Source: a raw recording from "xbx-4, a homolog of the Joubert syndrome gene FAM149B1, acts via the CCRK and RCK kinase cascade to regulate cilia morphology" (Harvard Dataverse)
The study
The authors film GFP-tagged XBX-4 in sensory cilia of live C. elegans, wild type or dyf-18 mutant (DYF-18 is the worm's CCRK kinase), and make kymographs and particle velocity measurements.

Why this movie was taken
It is one of many recordings in AWA, amphid and phasmid cilia, collected to examine XBX-4 movement in the two genotypes. All deposited recordings are included, also those filed as not moving or discarded, so movement should not be assumed. Here the head of a dyf-18(ok200) animal is imaged at the cilia of the AWA olfactory neuron. Grey is XBX-4::GFP (488 nm), expressed from a gpa-4-derived AWA promoter (promoter and tag order inferred from the file name). Dendrites and autofluorescent tissue may also appear; nothing is labelled. Single plane, one panel, 281 frames 0.301 s apart (0 to 84.2 s), 0.133 µm per pixel (field about 68 µm). No stimulus is recorded; age, immobilisation and orientation are unknown. Light smoothing, fixed contrast with gamma 0.68 (brightest spots may clip), no bleach correction. The stack was probably motion-aligned: shifting black edges and whole-image jumps or rotations can be artefacts.

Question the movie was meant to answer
In a dyf-18 mutant, where is XBX-4::GFP in the AWA cilia, and does any of it move along them during the recording?

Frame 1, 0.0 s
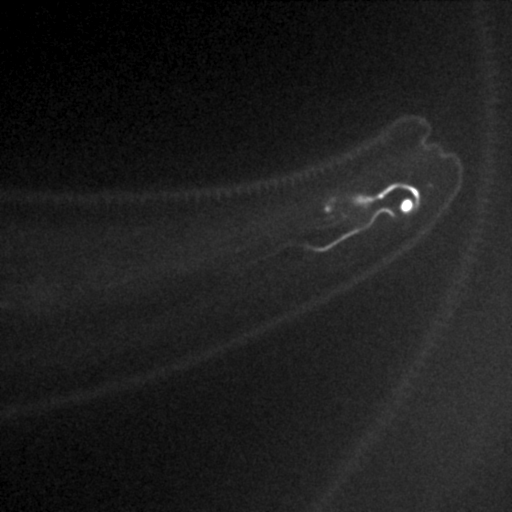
The AWA neurons are a left–right pair of olfactory neurons. Each sends a dendrite to the nose, where its cilium normally branches within the amphid sheath glia and detects odorants such as diacetyl. Cilia are built and maintained by intraflagellar transport (IFT), in which kinesins carry cargo toward the tip and dynein returns it. DYF-18/CCRK restrains this machinery and axonemal microtubules; in other work, its loss leaves AWA cilia elongated and poorly branched. The experiment asks where XBX-4::GFP resides without DYF-18, and whether it travels processively, as IFT cargo would, or stays put.

At the start, XBX-4 fills unbranched processes near the nose, consistent with that mutant shape. One bright process leaves a diffuse patch, probably the distal dendrite, passes a compact spot that may mark the ciliary base, and arcs round for about 8 µm to a swelling of 1–2 µm. The swelling, probably a tip accumulation, is so bright it may be clipped, hiding changes inside it. A dimmer process of about 15 µm hooks near it and runs posteriorly into a faint line. It could be the partner's cilium and dendrite, or the same cilium folded back. One frame cannot show transport.

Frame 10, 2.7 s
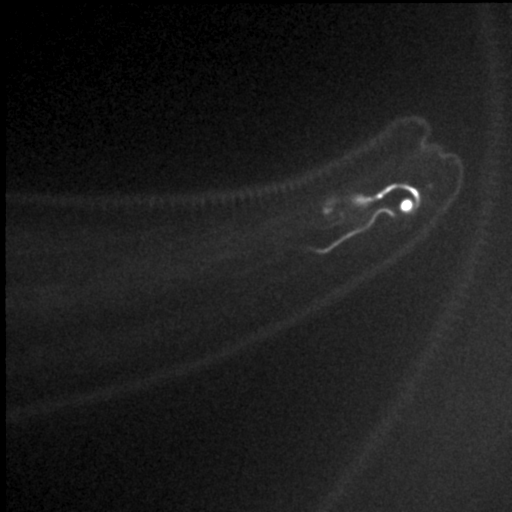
XBX-4 is already travelling along the AWA cilia in these 2.7 s, over a much larger pool that stays put. Faint peaks move along the arc from the putative base toward the swelling at about 0.7 µm/s. Others move along the dimmer process from its front end, near the swelling, toward the rear at about 1.5 µm/s. They stand only a few per cent above the steady signal, so single frames look unchanged. These speeds fit IFT: in other *C. elegans* cilia, anterograde cargo moves at about 0.75–0.8 µm/s in middle segments and 1.2–1.3 µm/s in distal ones, and retrograde cargo at about 1.1–1.35 µm/s (PMC3112216). So short a stretch gives the dimmer process's speed only provisionally, and clipping hides arrivals in the swelling.

The head tissue also shifts slightly. The putative base spot and diffuse patch move about 0.1 µm relative to the swelling, and the posterior spot and rear of the dimmer process about 0.2–0.3 µm, while the faint posterior line fades. This shared shift probably reflects slight flexing or tilting of the head, not XBX-4 loss.

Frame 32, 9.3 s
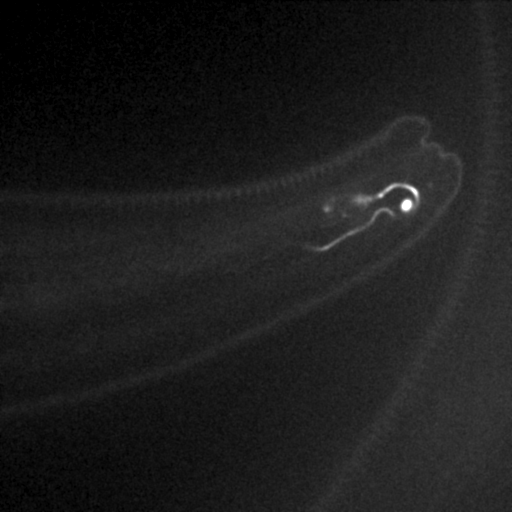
XBX-4 moves in one direction along each process while most of its pool stays in place. Peaks leave the putative base and follow the arc at about 0.6 µm/s, covering roughly half of it in these 6.6 s. On the dimmer process, peaks a few seconds apart run from the front end, round the hook and down the straight rear segment at about 1.5 µm/s, taking about 8 s for the 12 µm. They pass through the weaker stretch behind the hook, so hook and rear segment belong to one process. No clear return traffic appears, though retrograde trains could be too faint.

The direction bears on whose cilium this is. If the trains are anterograde in both, the dimmer process would be the outer part of the same cilium, folded back past the swelling, and the faster speed would suit a distal segment driven by OSM-3 alone. A partner's cilium with a posterior base would have to show only retrograde trains, which seems less likely.

The putative base spot moves back by about 0.15 µm and the rear of the dimmer process swings by about 0.3 µm with the nearby body wall, so the tissue probably carries them passively.

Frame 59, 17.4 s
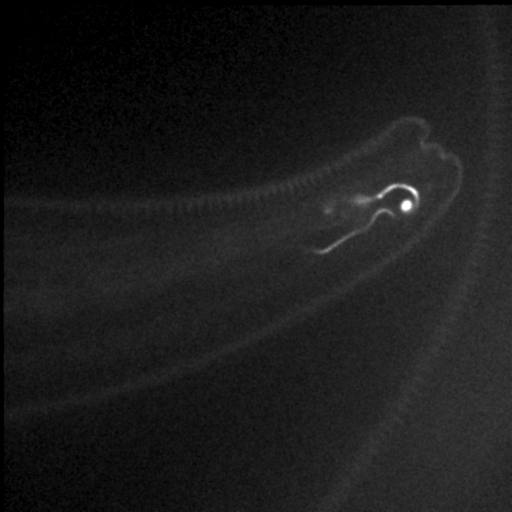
XBX-4 keeps flowing outward from the putative base at about 0.6 µm/s along the arc, and from the hook toward the rear of the dimmer process at about 1.5 µm/s. On the dimmer process, clear peaks pass mid-length near 11, 13 and 15 s, about one every 2 s, and again none clearly runs the other way. The steady pool beneath them is unchanged in place: the bend is the brightest stretch of the arc, and the swelling neither visibly grows nor empties, although clipping would hide modest changes.

Arriving trains without growth suggest that XBX-4 also leaves the swelling, or that the swelling is a wide or turning part of the cilium that trains pass through. In mammalian cells, mutating ICK, a relative of DYF-5 that CCRK phosphorylates, lets IFT proteins build up at bulged tips (PMC8500422). Poor recycling could therefore contribute here, but this movie cannot test that without a wild-type comparison.

The rear of the dimmer process shifts sideways by about 0.3 µm and the body wall farther back by more, while the swelling hardly moves. That gradient fits passive head rotation or residual alignment error, distinct from the trains, which travel along the process.

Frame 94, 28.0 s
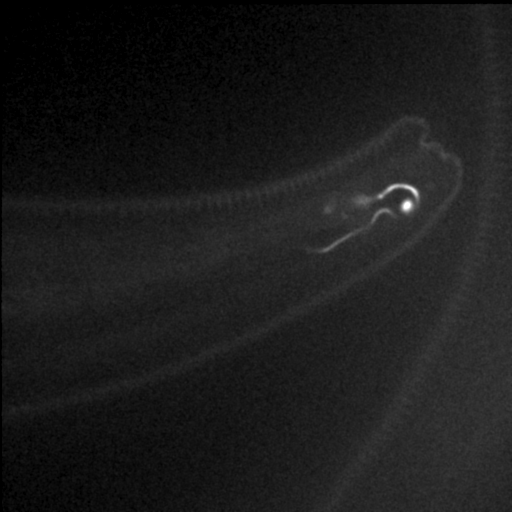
Transport continues on both processes: XBX-4 peaks follow the arc outward at about 0.7 µm/s, with clear ones passing its middle near 22 and 26–27 s, and others run rearward along the dimmer process at about 1.5 µm/s. They ride on a bright pool that keeps its place, so most XBX-4 at any moment is either static or too densely packed to resolve.

That pool softens unevenly. The base spot loses about a fifth of its signal, and the swelling and the turn leading to it about an eighth each, but the top of the arc does not fade at all. The swelling's saturated core shrinks inside a softer halo. Bleaching should dim every part, and XBX-4 leaving the swelling would not also dim the base, so the cilium has probably begun to tilt through the focal plane, with some bleaching added.

The dimmer process fades slightly, and its faint front end still does not visibly join the swelling. A faint spot emerging beside the blurred posterior one likewise fits focal drift.

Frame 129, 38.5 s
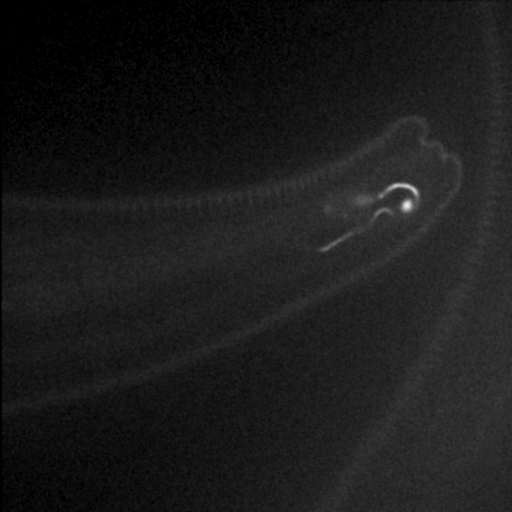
XBX-4 still travels outward along the arc, at about 0.5 µm/s, and rearward along the dimmer process, at about 1.6 µm/s, even as much of the signal dims. Trains on the dimmer process remain a few seconds apart. The fading is therefore not a halt in transport.

The loss is patchy. The base spot falls by about a third, the turn by about a quarter, and the swelling and dimmer process by about a fifth, whereas the top of the arc loses only about 5%. The swelling's core has dropped below saturation and looks like a smooth, single mass. Photobleaching would have dimmed the top of the arc as well, so tilt probably dominates, with the arc's two ends moving out of focus while its top stays in. Slow dispersal of XBX-4 from the ends cannot be excluded.

The stretch behind the hook weakens and the faint posterior line is nearly lost, while the straight rear segment holds its place. A small posterior spot sharpens as its neighbour blurs, which also favours tilt over any change in the cilium's length.

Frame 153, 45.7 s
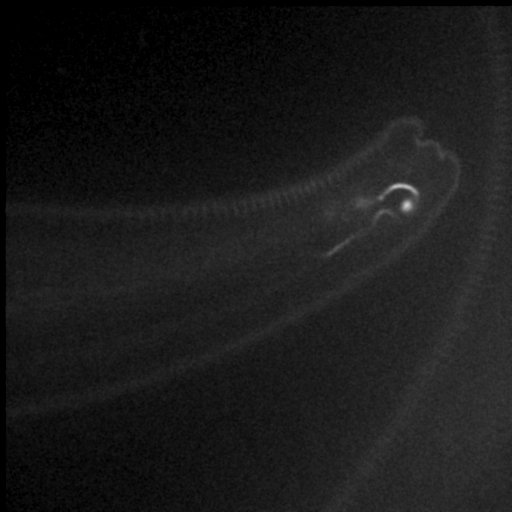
XBX-4 keeps moving outward along the arc at about 0.7 µm/s and rearward along the dimmer process at about 1.6 µm/s, although the head makes a sharper movement in the last second or so. One peak passes the middle of the arc near 45 s, during that movement, so trains can be told apart from tissue sway: they travel along the cilium, whereas the tissue swings across it.

The pool stays in place beneath them. The swelling and the turn dim further while the top of the arc holds its brightness, again more like tilt than bleaching or loss.

The surrounding tissue swings about the swelling: the putative base spot shifts by about 0.3 µm, the rear of the dimmer process by about 0.7–0.8 µm and the farther body wall by more than 1 µm. The head has probably bent or slid, and motion correction then re-centred the image on the brightest cilium, so part of this swing may come from alignment. The visible rear end of the dimmer process shortens by roughly 0.5 µm. Retraction that fast is unlikely, so it has probably tilted out of focus.

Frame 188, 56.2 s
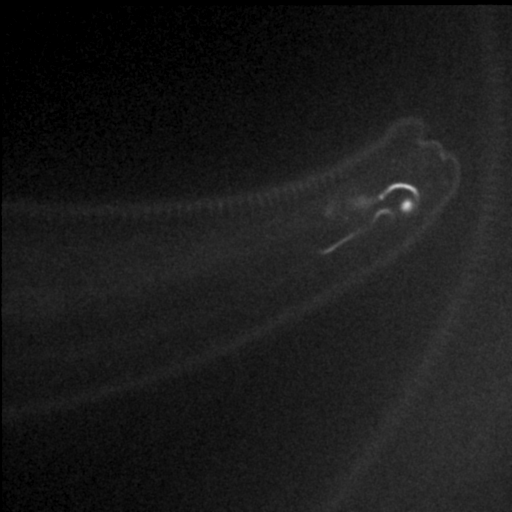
Outward transport of XBX-4 goes on through another 10.5 s, at about 0.7 µm/s along the arc and 1.4 µm/s rearward along the dimmer process, with one clear peak crossing the middle of the arc near 51–52 s. No return traffic is resolved.

The pool flickers for a different reason. Between about 52 and 55 s, the base spot, turn, swelling and dimmer process all weaken together, and then all recover within a second or two. Trains at the measured speeds would cover only 1–3 µm in that time, so they could not refill such distant parts at once, and bleaching cannot reverse. Focus therefore probably explains much of the recent dimming, while the top of the arc, which changes least, stays nearest the focal plane.

The rear of the dimmer process swings back by about 0.4 µm and regains a few tenths of a micron of its visible end, supporting tilt rather than retraction earlier. The putative base spot shifts by nearly 0.2 µm and the body wall by more, consistent with head flexing or alignment error carrying the cilia passively.

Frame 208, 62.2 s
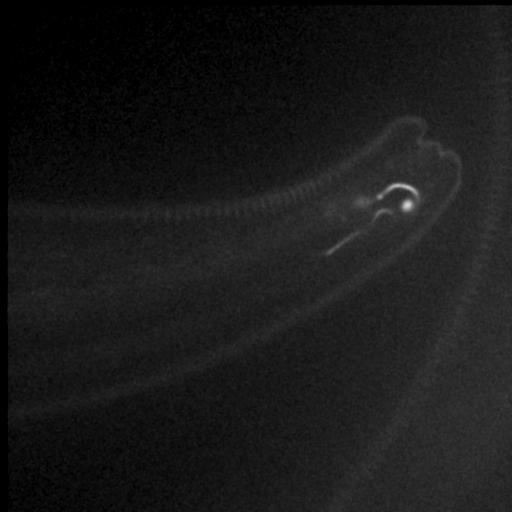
XBX-4 trains are still clear on the dimmer process, running from the hook toward the rear at about 1.6 µm/s. On the arc, outward movement at roughly 0.5 µm/s is only just above noise, with one possible peak near 60 s, partly because the arc's base and turn are now weaker. The pool keeps its place: the top of the arc is still bright, and the swelling holds its smooth signal without growing.

The turn toward the swelling loses some brightness while the swelling does not gain. The turn's earlier brightening was therefore probably focus, since a single train carries only a few per cent of the local signal.

Head movement accounts for the main visible change, largely toward the end. The putative base spot moves about 0.3 µm farther from the swelling, opening the arc slightly, probably because the cilium tilts or flexes with its surrounding tissue. The rear of the dimmer process swings by only about 0.2 µm and looks slightly shorter, again fitting tilt better than retraction. Body walls farther back shift by more, so the head has probably rocked or slid, with realignment adding some of the displacement.

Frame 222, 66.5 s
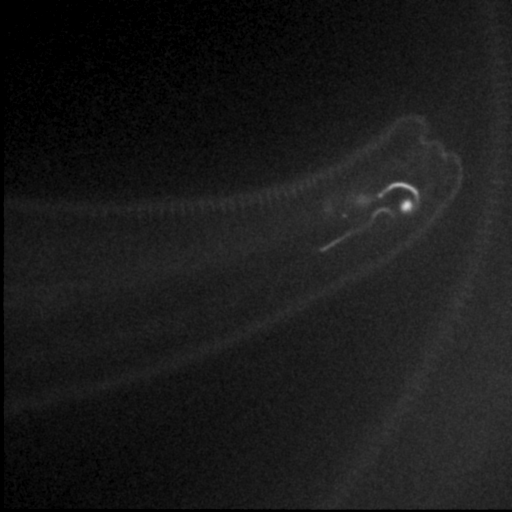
XBX-4 movement becomes harder to resolve in these 4.3 s. The dimmer process shows weak rearward traffic at about 1.2–1.4 µm/s, while no train stands out on the arc. A train moving at the arc's earlier speed would cover less than 3 µm here, so a short gap between trains is as likely as a slowing of transport. The steady pool stays in place: the top of the arc is bright, and the swelling keeps its smooth, rounded signal without clear growth.

The head swings mainly in the last second or so. The posterior body walls shift by roughly 1–1.5 µm and the rear of the dimmer process by about 0.6 µm in the same direction, while the putative base spot moves about 0.3 µm. This gradient again fits passive flexing or realignment about the bright cilium.

The dimmer process runs faintly but continuously from its hook into the straight rear segment, in line with trains having crossed that stretch. Its visible rear end lengthens by about 0.5 µm and a posterior spot sharpens, both favouring tilt over growth. The front end still stops short of the swelling, so any link between the two is unseen.

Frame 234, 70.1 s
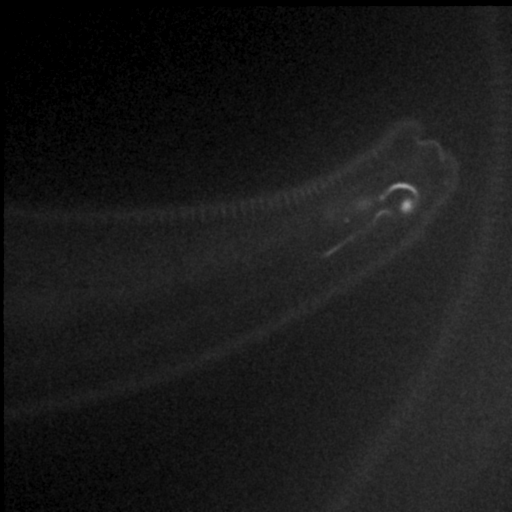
No XBX-4 train can be resolved on either process in these 3.6 s, which end with a sudden head movement. The interval is short and the signal weak, so this is a loss of visibility rather than evidence that transport stopped.

The pool stays in place until the last 0.6 s or so, when the cilia dim abruptly. Over the interval, the base spot and turn lose about a quarter of their signal and the swelling and dimmer process about a fifth, while the top of the arc loses least. Neither bleaching nor emptying of the swelling would readily cause such a sudden, shared loss, so the cilia have probably tilted or dropped out of focus.

The tissue swings back against its previous direction. The putative base spot moves about 0.4 µm, partly toward the swelling, and stands apart from the bend because the stretch between them has faded. The posterior spot and the rear of the dimmer process move about 0.8 µm and the posterior wall more, the gradient expected of passive rotation or realignment. The dimmer process also weakens behind its hook, as expected of a continuous process dipping out of focus there.

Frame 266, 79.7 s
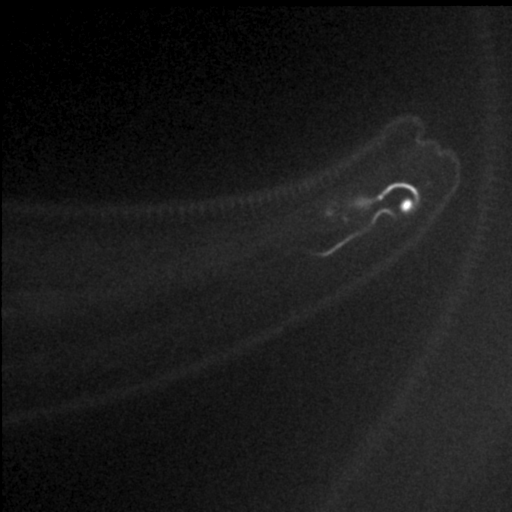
The XBX-4 pool in the AWA cilia proves intact: after about 8 s of dimness, most of it brightens together within roughly a second, near 79 s. The base spot and turn gain more than half, and the swelling and dimmer process about a third or more, but the top of the arc hardly changes. At the speeds measured earlier, trains could travel only about 1–1.5 µm in that time, so transport could not refill these parts together. The head has probably rocked the arc's ends and the dimmer process back into focus, since the posterior spots sharpen too. The fading of these parts since about 28 s was therefore probably more focus than bleaching or dispersal. The swelling just reaches clipping again.

Trains cannot be resolved while the cilia are dim. Only rather bright ones would have shown, so transport may well have continued unseen.

The putative base spot now joins the arc to the diffuse patch, supporting a continuous dendrite-to-cilium path. The dimmer process is clearer behind its hook and regains part of its faint posterior line. Its front end curves beneath the swelling without visibly joining it. A link could pass out of focus, and the rearward trains seen earlier still favour a folded cilium over a partner's.

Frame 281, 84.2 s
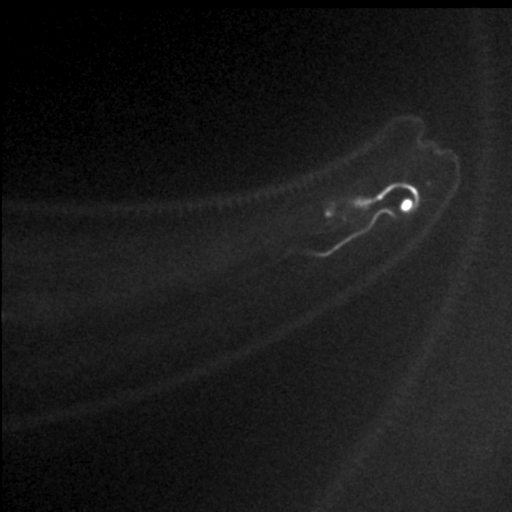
XBX-4 transport comes back into view on the dimmer process, again running from the hook toward the rear at about 1.4 µm/s, as the pool ends the recording in its original places. On the arc, rapid brightening masks any trains.

Most of the pool brightens further, mostly over about a second near 81–82 s: the base spot by more than half, and the turn, dimmer process and swelling by about a quarter to a third. The top of the arc instead dims by about a fifth, and the putative base moves less than 0.1 µm. This opposite change points to the cilium tilting, its ends entering focus as its top leaves, not to a wave of delivery. The base spot and dimmer process finish about 15–18% below their first values, so modest bleaching is likely, and little XBX-4 need have been lost.

The dimmer process is now unbroken from its front end to the posterior kink. The front end still stops roughly 1–1.5 µm short of the swelling, so a join is unseen. A faint thread runs from the arc toward the nose, perhaps a fine branch or a neighbouring structure.

Across 84 s, XBX-4 in this mutant thus forms a large steady pool, with trains moving through it in one resolved direction on each process.

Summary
AWA cilia detect odorants near the nose and are built by intraflagellar transport (IFT), which the kinase DYF-18 normally restrains. In this mutant, XBX-4 fills smooth, largely unbranched processes. One runs from a diffuse patch, probably distal dendrite, past a putative base spot and around an 8 µm arc to a very bright swelling. A dimmer process of about 15 µm hooks near the swelling and runs posteriorly. It is more likely the same cilium folded back than the partner's.

Most XBX-4 stays in place, but trains a few per cent brighter than the pool move through it. On the arc they run from base toward swelling at about 0.6–0.7 µm/s, clear until about 56 s and doubtful to about 60 s. On the dimmer process they run from hook toward rear at about 1.5 µm/s, every few seconds, until about 66 s and again after about 80 s. The head swung repeatedly, notably near 45, 62, 66 and 70 s. The arc's ends, the swelling and the dimmer process faded from early on, most from about 28 s, and recovered together after about 79 s, while the top of the arc kept its signal until it dimmed at the end. That pattern points mainly to tilt and focus, with modest bleaching, rather than XBX-4 loss or cilium retraction.

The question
XBX-4 lies along both processes, brightest in the swelling and along the arc, and weaker in the presumed dendrite; the frames at 0.0, 17.4 and 84.2 s show this best. Whose cilium the dimmer process is remains inferred.

Yes, some XBX-4 moves along the cilia. The first 30 s are the strongest evidence, because focus was best and many tracks cross the processes; paths beside the cilia show none. The speeds match IFT in other *C. elegans* cilia, about 0.75–0.8 µm/s in middle and 1.2–1.3 µm/s in distal segments (PMC3112216). No return traffic was resolved, but retrograde trains below roughly 6–10% of the local signal could be missed, and clipping hides traffic within the swelling. The gap in tracks between about 66 and 80 s coincides with poor focus and does not show that transport stopped. Without a matched wild type, nothing here can be attributed to losing DYF-18.

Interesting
1. XBX-4 moves about twice as fast on the dimmer process as on the arc. The arc could be a region shared by kinesin-II and OSM-3, and the dimmer process a distal region driven by OSM-3 alone. Alternatively, the faster trains could be retrograde. In another recording of this mutant, trains sped up from about 0.4 to 1.1 µm/s along one cilium. I am confident of the speeds in the image plane, less so of the motors. Tagged kinesin-II and OSM-3 imaged with XBX-4 would decide.

2. The dimmer process may be the same cilium folded back. Its trains run away from the swelling, and in a third recording of this mutant outward trains follow a cilium that loops posteriorly. No join to the swelling is visible, and arrivals on the arc did not predict those on the dimmer process. Confidence is moderate. Three-dimensional imaging with a base marker in many animals would test it.

3. The swelling holds far more XBX-4 signal than the arc. It could be an accumulation from poor retrieval, a bulb of membrane, or a cilium turning along the optical axis, through which trains pass. I am confident it is there, but not of its cause. Z-stacks with membrane and IFT markers, plus photobleaching recovery, in wild type and mutant would separate these.

